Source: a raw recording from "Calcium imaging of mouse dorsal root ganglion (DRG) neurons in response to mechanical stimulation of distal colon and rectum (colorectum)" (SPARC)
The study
The authors keep mouse colorectum, spinal nerves and T12 to S1 DRGs connected in a warm Krebs bath, stimulate the colorectum mechanically (distension, mucosal shear) and then chemically (acidic hypertonic solution, inflammatory soup), and record which DRG neurons respond and where they lie.

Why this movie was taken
It is one of many recordings collected across ganglia, animals and stimuli, and was not chosen for what it shows. It films the S1 DRG of a male mouse, 18.7 weeks, zymosan group. The stimulus, read from the file name, is fluid flow along the colorectal lining (mucosal shear); its onset is not recorded. VGLUT2 sensory neurons express GCaMP6f (brighter when calcium rises); only a small share of a ganglion's neurons serve the colon. Top: widefield fluorescence, reduced in size. Bottom: same field, aligned, each spot's rise over baseline relative to its surroundings (black none, white 4%), lightly smoothed in space and time; it hides field-wide changes, and focus shifts, movement, debris or dust can light it up. 175 frames, one in 12 of 2100, so brief events can be missed. No time stamps; complete recordings in this series last about 30 to 35 s. Scale not recorded.

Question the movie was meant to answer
Does calcium change in any neurons of this ganglion during the recording, and if so, where and when?

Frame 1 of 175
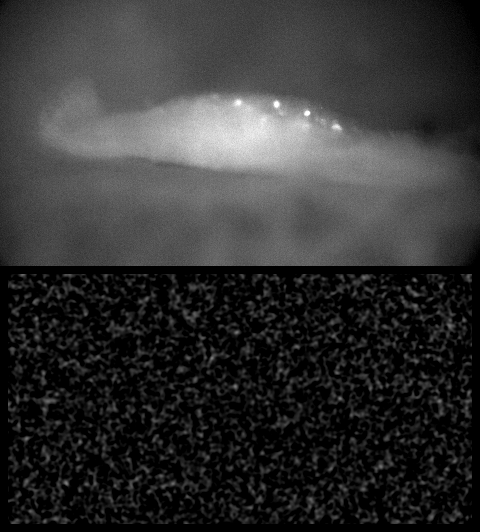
The S1 dorsal root ganglion holds the cell bodies of sensory neurons whose axons run from pelvic and other peripheral tissues to the sacral spinal cord. It appears here as a spindle-shaped swelling that tapers at both ends into nerve or root, though the frame does not show which end faces the cord. Colonic afferents end in the gut wall, and in other work fluid shear over the lining opens mechanically gated channels in some of them. The resulting spikes travel to the ganglion and can invade the cell body, where voltage-gated channels admit calcium and GCaMP6f brightens within a fraction of a second, then fades more slowly. The experiment asks which of these neurons, probably few, do so; zymosan, commonly used to inflame the colon, may have altered their sensitivity.

At the start the ganglion shows no localized calcium rise: the rise-over-baseline map has only fine speckle, equally dense over ganglion and surrounding bath. The diffuse glow probably combines resting GCaMP6f, out-of-focus cells and tissue autofluorescence. Four or so compact bright spots along one margin are probably neurons with high resting calcium or strong expression, perhaps injured in dissection, but debris is possible. Their brightness alone does not indicate firing.

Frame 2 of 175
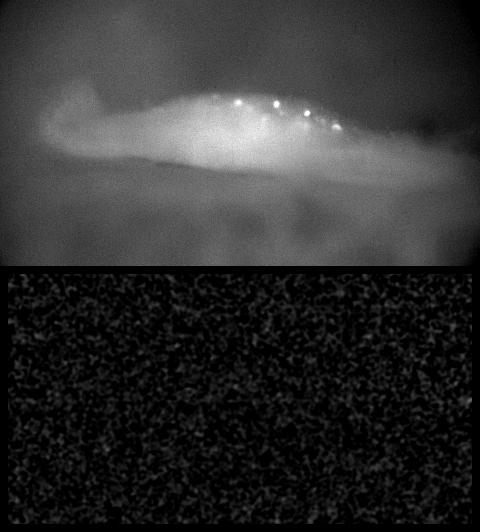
The ganglion's neurons remain quiet over this short interval, roughly 0.2 s if the recording has the usual length: no cell body shows a calcium rise that stands out from the noise. The speckle in the rise map is fainter than before but just as evenly spread over ganglion and bath, so the dimming reflects noise, probably heavier time-averaging away from the recording's first frame, and not neurons losing calcium.

The compact bright spots along the margin hold their places and brightness, with no matching signal in the map. If they are neurons, their calcium is steady, which fits high resting calcium or strong expression better than a burst of spikes, though inert debris would look the same. Because the onset of flow is unknown, this silence cannot yet be read as insensitivity to shear; colonic afferents here may simply not have been stimulated, or may lie too deep to be seen.

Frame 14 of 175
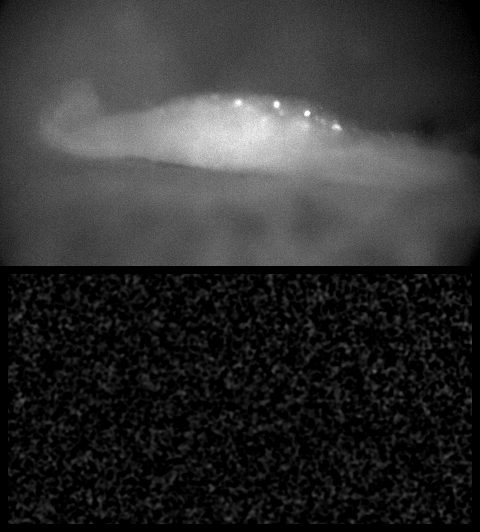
The ganglion's visible neurons stay quiet through roughly the first two and a half seconds, if the recording has the usual length. No cell-sized calcium rise persists from one frame to the next in the rise map, and its speckle keeps reshuffling equally over ganglion and bath, as noise would. The frames are about 0.2 s apart, and GCaMP6f in cell bodies usually takes several tenths of a second or longer to fade. A train of spikes invading a well-focused soma should therefore have lasted over several frames, although a single spike or a deep, blurred cell could still go undetected.

The compact spots along the margin also remain steady, which makes repeated bursting in them less likely but does not separate calcium-loaded neurons from debris. This stretch most likely shows the ganglion at rest, perhaps before flow reaches the colorectal lining, and gives a quiet reference for judging any later response.

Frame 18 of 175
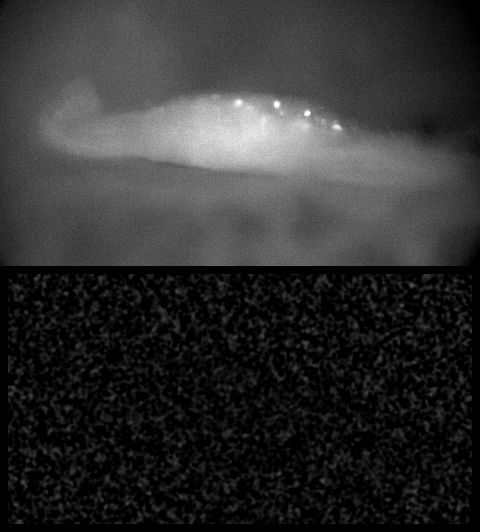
The ganglion lurches about three seconds in, if the recording has the usual length, yet none of its visible neurons shows a calcium rise. The compact marginal spots, the nerve and the curled end, nearly still until now, shift together at frame 17 by less than a tenth of a spot's width and largely return by the next frame. Fluid entering the attached colon would probably tug on the preparation in this way, so flow may have just begun, although handling or bath movement would look the same. In two L6 ganglia filmed under shear in this series, the tissue also moved abruptly after a still period, and several neurons brightened within a second or so.

No cell-sized rise builds in the rise map here, where the grains reshuffle and are no stronger over the ganglion than over the bath. The map would hide an increase shared by the whole ganglion, but the widefield glow shows no obvious brightening, which argues against large, synchronous depolarization of many neurons.

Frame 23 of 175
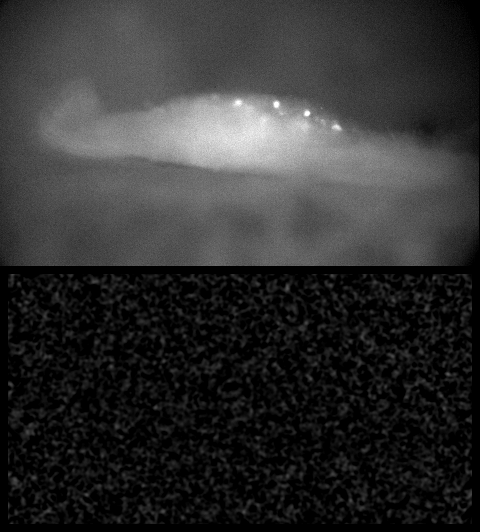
The ganglion's visible neurons still show no calcium response about four seconds in, if the recording has the usual length, although the tissue keeps making tiny shared jerks through this interval. The rise map gains no cell-sized signal that lasts. Its brightest grains and short-lived loops, including some beside the tapering nerve, are as weak as the flicker over the bath and vanish within a frame or two, so they are noise and not somata filling with calcium. The compact spots along the margin keep their brightness.

If the lurch just before marked the start of flow, about a second has passed without any well-focused soma responding. In other work, mucosal afferents are generally silent at rest and answer light stroking with a brief burst of spikes [PMC6288476], so the first second is when a clear response would be expected. In other work inflamed colonic afferents can become more excitable, and some fire spontaneously; neither kind of activity is detectable here after zymosan.

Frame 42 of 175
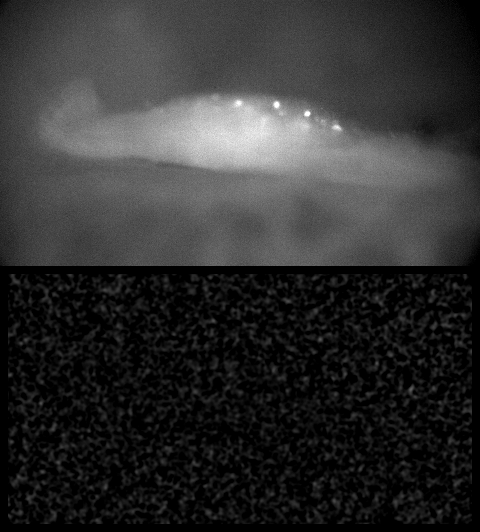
The ganglion's visible neurons remain at rest to about eight seconds, if the recording has the usual length, while the whole preparation settles and then jerks slightly again. No cell body gains a calcium rise that persists in the rise map. The brightest grain now, beside the margin of the tapering nerve, is faint, smaller than the compact spots and absent shortly before, so it is better read as noise than as a soma or axon filling with calcium. The compact spots keep their brightness and the ganglion's glow does not rise.

In other work, slowly adapting afferents fire for as long as a stimulus lasts, and their somatic calcium should then build up over seconds. Nothing accumulates here, which argues against sustained, vigorous firing in well-focused cells, though brief firing could be missed. The renewed tugging makes it likelier that something is acting on the tissue, probably flow, and that any colonic neurons it excites are too few, too deep or firing too sparsely to register.

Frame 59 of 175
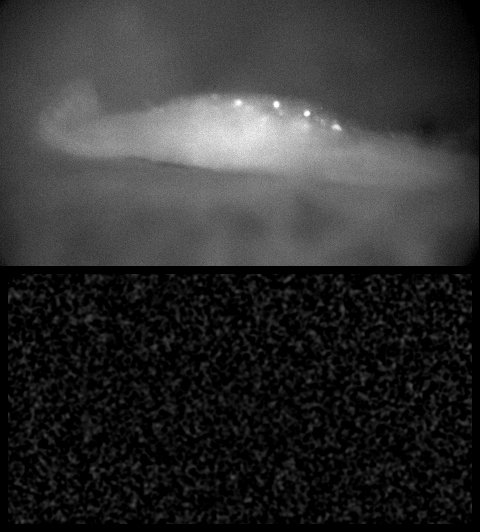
The ganglion's visible neurons remain quiet through about the first third of the recording, roughly 10 to 12 s if it has the usual length. No cell body gains a calcium rise that lasts. A faint patch does come and go for about three seconds where the tapering nerve leaves the field, but it sits at the end of a weak line running straight across the image, so a camera readout seam explains it better than axons filling with calcium. The grain beside the nerve in the previous note has faded, which supports reading it as noise.

Conduction delay is unlikely to explain this silence. Even unmyelinated afferents conducting at roughly half a metre per second would carry spikes over the few centimetres from colon to ganglion within about a tenth of a second. If shear had strongly excited a well-focused neuron, its soma should have brightened almost at once. More likely any responding cells are deep, sparsely firing or in another ganglion: in similar preparations 91% of mechanosensitive colorectal neurons were in L6 and only 8% in S1 [PMC6513768].

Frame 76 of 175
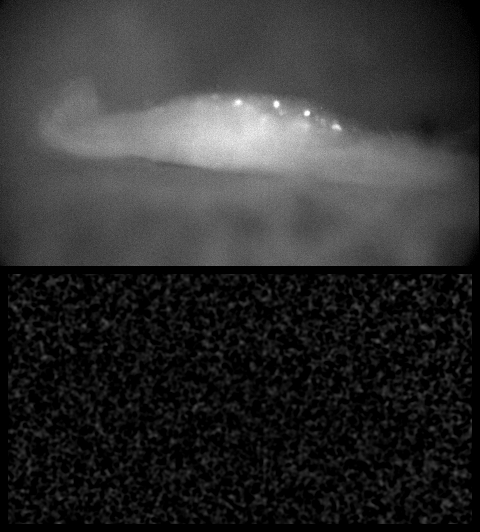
The ganglion's visible neurons stay at rest to roughly 13 to 15 s, if the recording has the usual length. No cell body develops a calcium rise that outlasts the flicker, the brightest grains being as weak and brief over the ganglion as over the bath, and the compact marginal spots keep their brightness.

Silence in the cell bodies need not mean silence in the axons. In other work, a sensory neuron's soma sits on a side branch, and some spikes pass the branch point toward the cord without fully invading it, so sparse firing could leave little somatic calcium. The ganglion's diffuse glow would also dilute the fractional rise of any deep cell. Both could hide weak responses, but neither easily hides strong, sustained firing in a well-focused soma. The tissue now lies almost still, so these frames give no sign of whether flow continues.

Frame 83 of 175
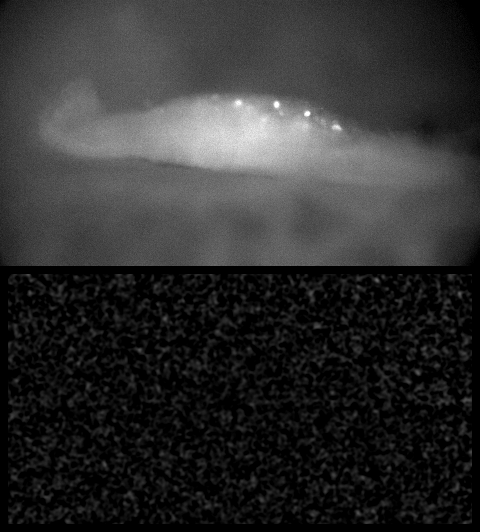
The ganglion's visible neurons remain at rest to nearly the halfway point, roughly 14 to 17 s if the recording has the usual length. No cell body gains a lasting calcium rise, even as the preparation gives another small shared jerk: the brightest grains lie over the bath beyond the ganglion margin, where there are no somata, and are no stronger than the usual flicker. The compact marginal spots keep their brightness.

The S1 ganglion is a possible but sparse place to find a shear response. Pelvic-nerve afferents from the distal colon have their somata in lumbosacral ganglia [PMC6288476], but in similar preparations only 8% of 791 mechanosensitive colorectal neurons lay in S1, about a fifth of those responded to shear alone, and none combined shear and distension sensitivity [PMC6513768]. That is about one shear-sensitive S1 neuron per mouse. Silence in one focal layer is therefore what chance alone would often give, even with flow running.

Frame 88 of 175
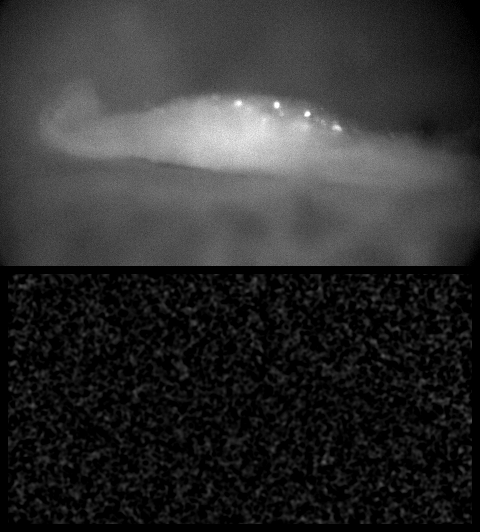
The ganglion's visible neurons remain at rest as the recording passes its midpoint, about 15 to 18 s in if it has the usual length. No cell body gains a calcium rise that lasts. The speckle in the rise map reshuffles over ganglion and bath alike, and the compact marginal spots hold their brightness.

Most of this silence is expected whether or not flow has begun. In other work, VGLUT2 marks most DRG neurons, so GCaMP6f probably reports mainly on cells serving skin, muscle and other pelvic organs, which shear in the colon should not excite. Their steady calcium also gives no sign of the ectopic firing that cut or damaged axons can produce, although weak or deep activity would escape detection. The few colonic cells cannot be picked out while they are quiet. VGLUT2-Cre also labels only about 78% of traced colorectal neurons [PMC6513768], so some may carry no reporter at all.

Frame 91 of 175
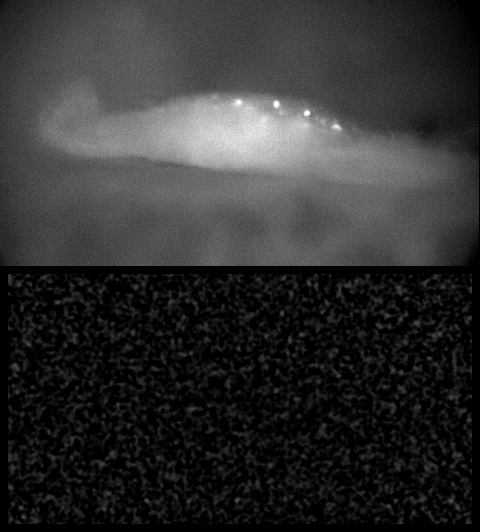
The ganglion's visible neurons remain at rest just past the midpoint, over about half a second if the recording has the usual length. No cell body gains a calcium rise that lasts. A faint streak briefly lies near the margin of the tapering nerve in the rise map just as the tissue moves, so a slight displacement of the nerve's edge explains it better than axons filling with calcium.

The compact marginal spots jump together by about a tenth of their width and return within two or three frames, keeping their brightness, as anchored tissue would if tugged. This is the strongest of several such jerks, which began about three seconds into the recording, so it is unlikely to mark the start of flow. Repeated tugging fits fluid already moving through the attached colon, though bath movement or handling would look the same. If flow is running, it has not yet evoked a detectable somatic response here.

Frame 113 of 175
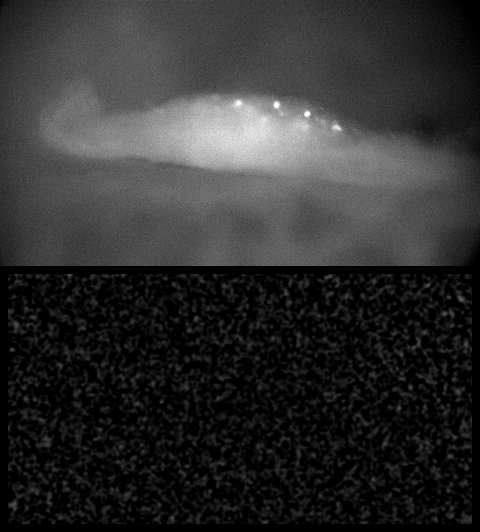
The ganglion's visible neurons remain at rest to roughly 19 to 23 s, if the recording has the usual length. No cell body gains a calcium rise that lasts. The brightest grains in the rise map are weak and brief, and the most noticeable now lies over the bath, away from any somata. The compact marginal spots keep their brightness while the preparation continues to make tiny shared jerks, the latest in the last two frames.

If the first lurch, about three seconds in, marked the start of flow, the neurons have now had some 16 s or more of stimulation. A well-focused neuron strongly excited by shear should have brightened by now, given fast conduction and slow GCaMP6f decay. None did. In other work, mucosal afferents answer stroking with a brief burst of spikes [PMC6288476], so a few spikes at flow onset could still have left too little somatic calcium to detect.

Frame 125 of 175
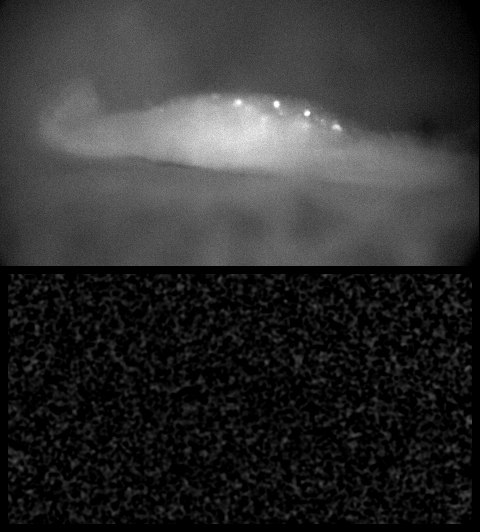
The ganglion's visible neurons remain at rest to roughly 21 to 25 s, if the recording has the usual length. No cell body gains a calcium rise that lasts. One faint grain now lies just outside the ganglion margin, near the compact spots, but it has no steady precursor and is as weak as the flicker over the bath, so noise or slight edge movement explains it better than a soma filling with calcium. The compact spots keep their brightness, though they jump together once more and spring back, as tugged tissue would.

In other work, some colonic afferents are normally insensitive to mechanical stimuli, and inflammation can make some of them responsive [PMC6288476]. If such cells lie in this ganglion, zymosan has not made any respond detectably here. Whether they stayed insensitive, were out of focus, or met no effective flow cannot be told from this silence.

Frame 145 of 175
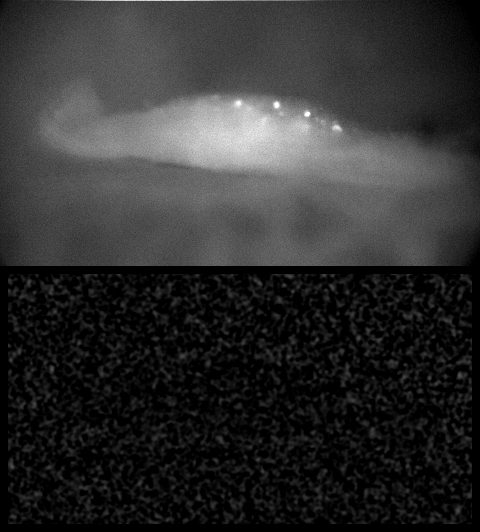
The ganglion's visible neurons remain at rest to roughly 25 to 29 s, if the recording has the usual length. No cell body gains a calcium rise that lasts: a faint cluster that appears briefly over the bath soon dissolves into speckle, and the compact marginal spots keep their brightness. The preparation lies almost still through most of this interval and then jerks again at its end, perhaps because flow has changed or stopped.

Shear can also reach afferents indirectly. In other work, mechanically sensitive enterochromaffin cells in the gut lining release serotonin, which excites nearby mucosal endings and could recruit neurons more gradually than direct gating of their channels. No gradual somatic rise is visible here, so neither route has produced a detectable response. In other work, inflammation or injury can also strengthen coupling through satellite glia, so that neighbouring somata become active together, and no such clusters appear. Both absences weigh against strong excitation in well-focused cells, but say little about shear sensitivity, because deep colonic cells could be missed and flow is not recorded.

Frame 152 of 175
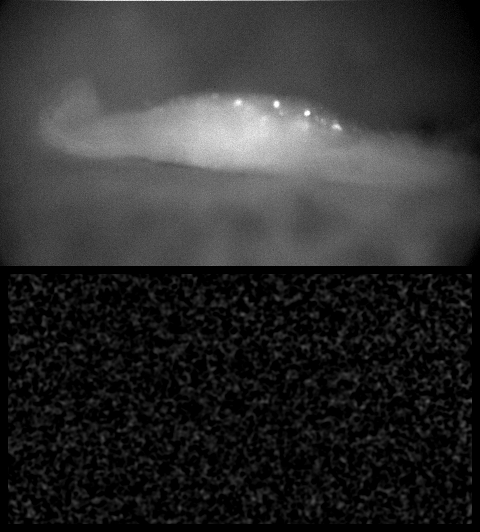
The ganglion's visible neurons remain at rest to roughly 26 to 30 s, if the recording has the usual length. No cell body gains a calcium rise that lasts: the speckle stays as weak over the ganglion as over the bath. A faint row of grains briefly crosses the ganglion and tapering nerve, but it runs straight across the middle of the field and does not follow the nerve's slope, so a camera readout line explains it better than axons filling with calcium. The compact marginal spots keep their brightness while the tissue relaxes smoothly from its last jerk.

That smooth settling after many seconds of intermittent tugging fits flow having ended, though nothing recorded here proves it. If so, neither its start, its course nor its end produced a detectable response, and the visible neurons probably include no strongly shear-activated colonic cell in good focus. Sparse spiking, or responders lying deeper, would still escape detection.

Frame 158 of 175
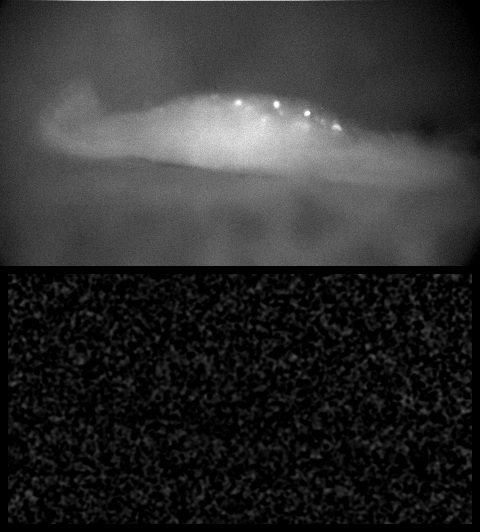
The ganglion's visible neurons remain at rest to roughly 27 to 31 s, if the recording has the usual length. No cell body gains a calcium rise that lasts. A single sharp speck appears for one frame over the bath beyond the curled end, too small and brief for a soma, so it is probably a detector hit or passing debris. The compact marginal spots keep their brightness.

In other work, DRG somata receive almost no synaptic input and most rest well below spike threshold, so their calcium mainly follows spikes arriving from the periphery. The continued quiet therefore probably means that few spikes are reaching the well-focused cells, as expected if most of them serve tissues other than the colon. It does not show whether shear activates colonic endings, because the onset of flow is unknown and sparse spikes or deep cells could still go undetected.

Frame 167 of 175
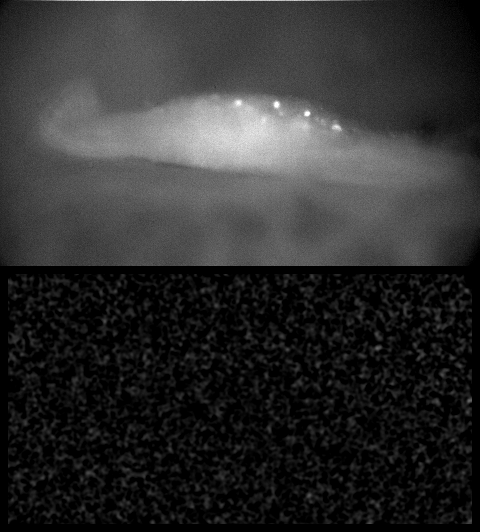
The ganglion's visible neurons remain at rest to roughly 29 to 33 s, close to the end of the recording if it has the usual length. No cell body gains a calcium rise that lasts. The brightest grain in the rise map now lies over the bath beside the tapering nerve, is absent shortly before, and is as weak as the usual flicker. The compact marginal spots keep their brightness.

The silence also cannot show that the pathway from colon to ganglion is intact. A nerve damaged in dissection, or axons that no longer conduct, would leave the somata just as quiet, and no neuron here responds to prove otherwise. Distension or inflammatory soup, tested on the same ganglion, could show whether colonic signals reach visible cells. The visible cells at least show no progressive calcium overload, as acutely dying neurons might, though steady calcium alone does not prove they are healthy.

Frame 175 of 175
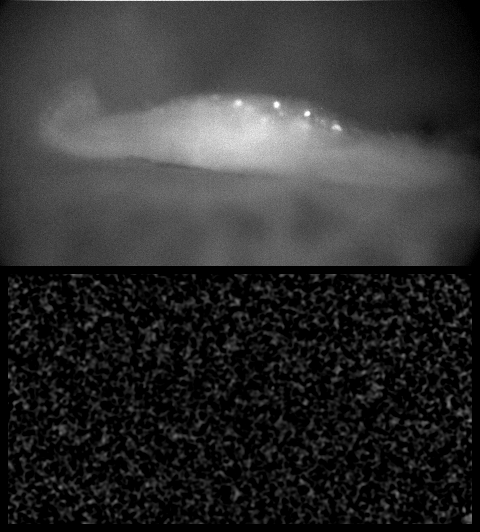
The ganglion's visible neurons end the recording as they began it, at rest: no cell body gains a lasting calcium rise, and the compact marginal spots keep their brightness relative to their surroundings. The ganglion's glow has faded by about 4% since the start, but the bath faded at least as much, so bleaching or a dimming lamp explains it better than falling calcium. The rise map's speckle strengthens in the last frame over ganglion and bath alike; time-averaging has fewer neighbouring frames to draw on there, so this is noise and not a late response.

To the question asked, the sampled frames show no detectable calcium change in any neuron at any time. The tugging from about three seconds onward makes absent flow less likely, though not excluded. The likeliest reason is that the well-focused cells mostly serve other tissues, because shear-sensitive colorectal neurons are scarce in S1 [PMC6513768]. Deep cells, brief events between sampled frames and lost conduction remain possible, so this silence does not show that S1 colonic afferents are insensitive to shear, or what zymosan did to them.

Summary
Sensory neurons of the S1 ganglion carry signals from pelvic and other tissues to the cord. In other work, shear on the colon lining opens mechanically gated channels in some colonic endings. Spikes then reach the ganglion within about a tenth of a second, and those that invade the soma admit calcium and brighten GCaMP6f.

None of these neurons visibly did so. From frame 1 to frame 175, about 30 to 35 s if the recording has the usual length, no cell body gained a calcium rise that lasted. Speckle in the rise map stayed as strong over the bath as over the ganglion, including in the noisier first and last frames. Four or so compact bright spots on one margin, probably neurons with high resting calcium or strong expression, kept their brightness within about 1% of their surroundings. The ganglion's broad glow faded by about 4%, as the bath did, so there was no mass depolarization. The tissue was nearly still until frame 17 (about 3 s), then made small shared jerks until about frame 148 (25 to 30 s), and afterwards settled smoothly. This probably reflects fluid entering and leaving the colon, but handling could do the same.

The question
No neuron showed a detectable calcium change, so there is no place or time of response to report. The movie answers the question partly. It is fairly clear for sustained firing in well-focused cells: a cell-sized rise of about 2% over the local glow lasting two seconds, or 3% lasting one, should have stood out. In two L6 ganglia filmed under shear, neurons rose by several percent, many of them soon after the tissue first moved. Frames 1, 23, 88, 145 and 175 show the same quiet ganglion. The answer is weak for brief events between sampled frames, sparse spikes, deep blurred cells, or a small rise shared by the whole ganglion. Scarcity is the likeliest reason: in similar preparations only 8% of mechanosensitive colorectal neurons were in S1, about a fifth of them shear-sensitive, or about one per mouse [PMC6513768]. Flow onset is not recorded and nothing proves that the colonic pathway still conducted; a distension recording of the same ganglion shows no clear soma response either. The silence therefore does not show that S1 afferents are insensitive to shear, or what zymosan did.

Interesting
1. The tissue jerks begin abruptly and end before the recording does, as if following the stimulus. I am fairly sure of the movement, moderately sure that flow caused it. Recording pressure or a flow trigger with the images would settle it.

2. The compact spots stay bright without fluctuating and lie along one margin. They could be injured, calcium-loaded neurons, strong expressors or debris. I am moderately sure they are not firing in bursts, though the brightest cores are saturated in the widefield view, and unsure what they are. A dead-cell dye, and potassium depolarization to see which spots can still brighten, would help.

3. The visible neurons show no spontaneous activity, although in other work inflammation or axon damage can provoke it. Most may rest well below threshold or serve tissues other than the colon. I am fairly sure for well-focused cells over this half minute. Longer recordings in zymosan and control ganglia, with colonic neurons retrogradely labelled, would test this.

4. One tapering end of the ganglion curls back on itself. It might be a slack or cut root or nerve; if it were the peripheral branch, colonic input would be lost. I am unsure, because its connections are out of view. Tracing it, then stimulating the pelvic nerve electrically while imaging, would show whether signals reach these somata.

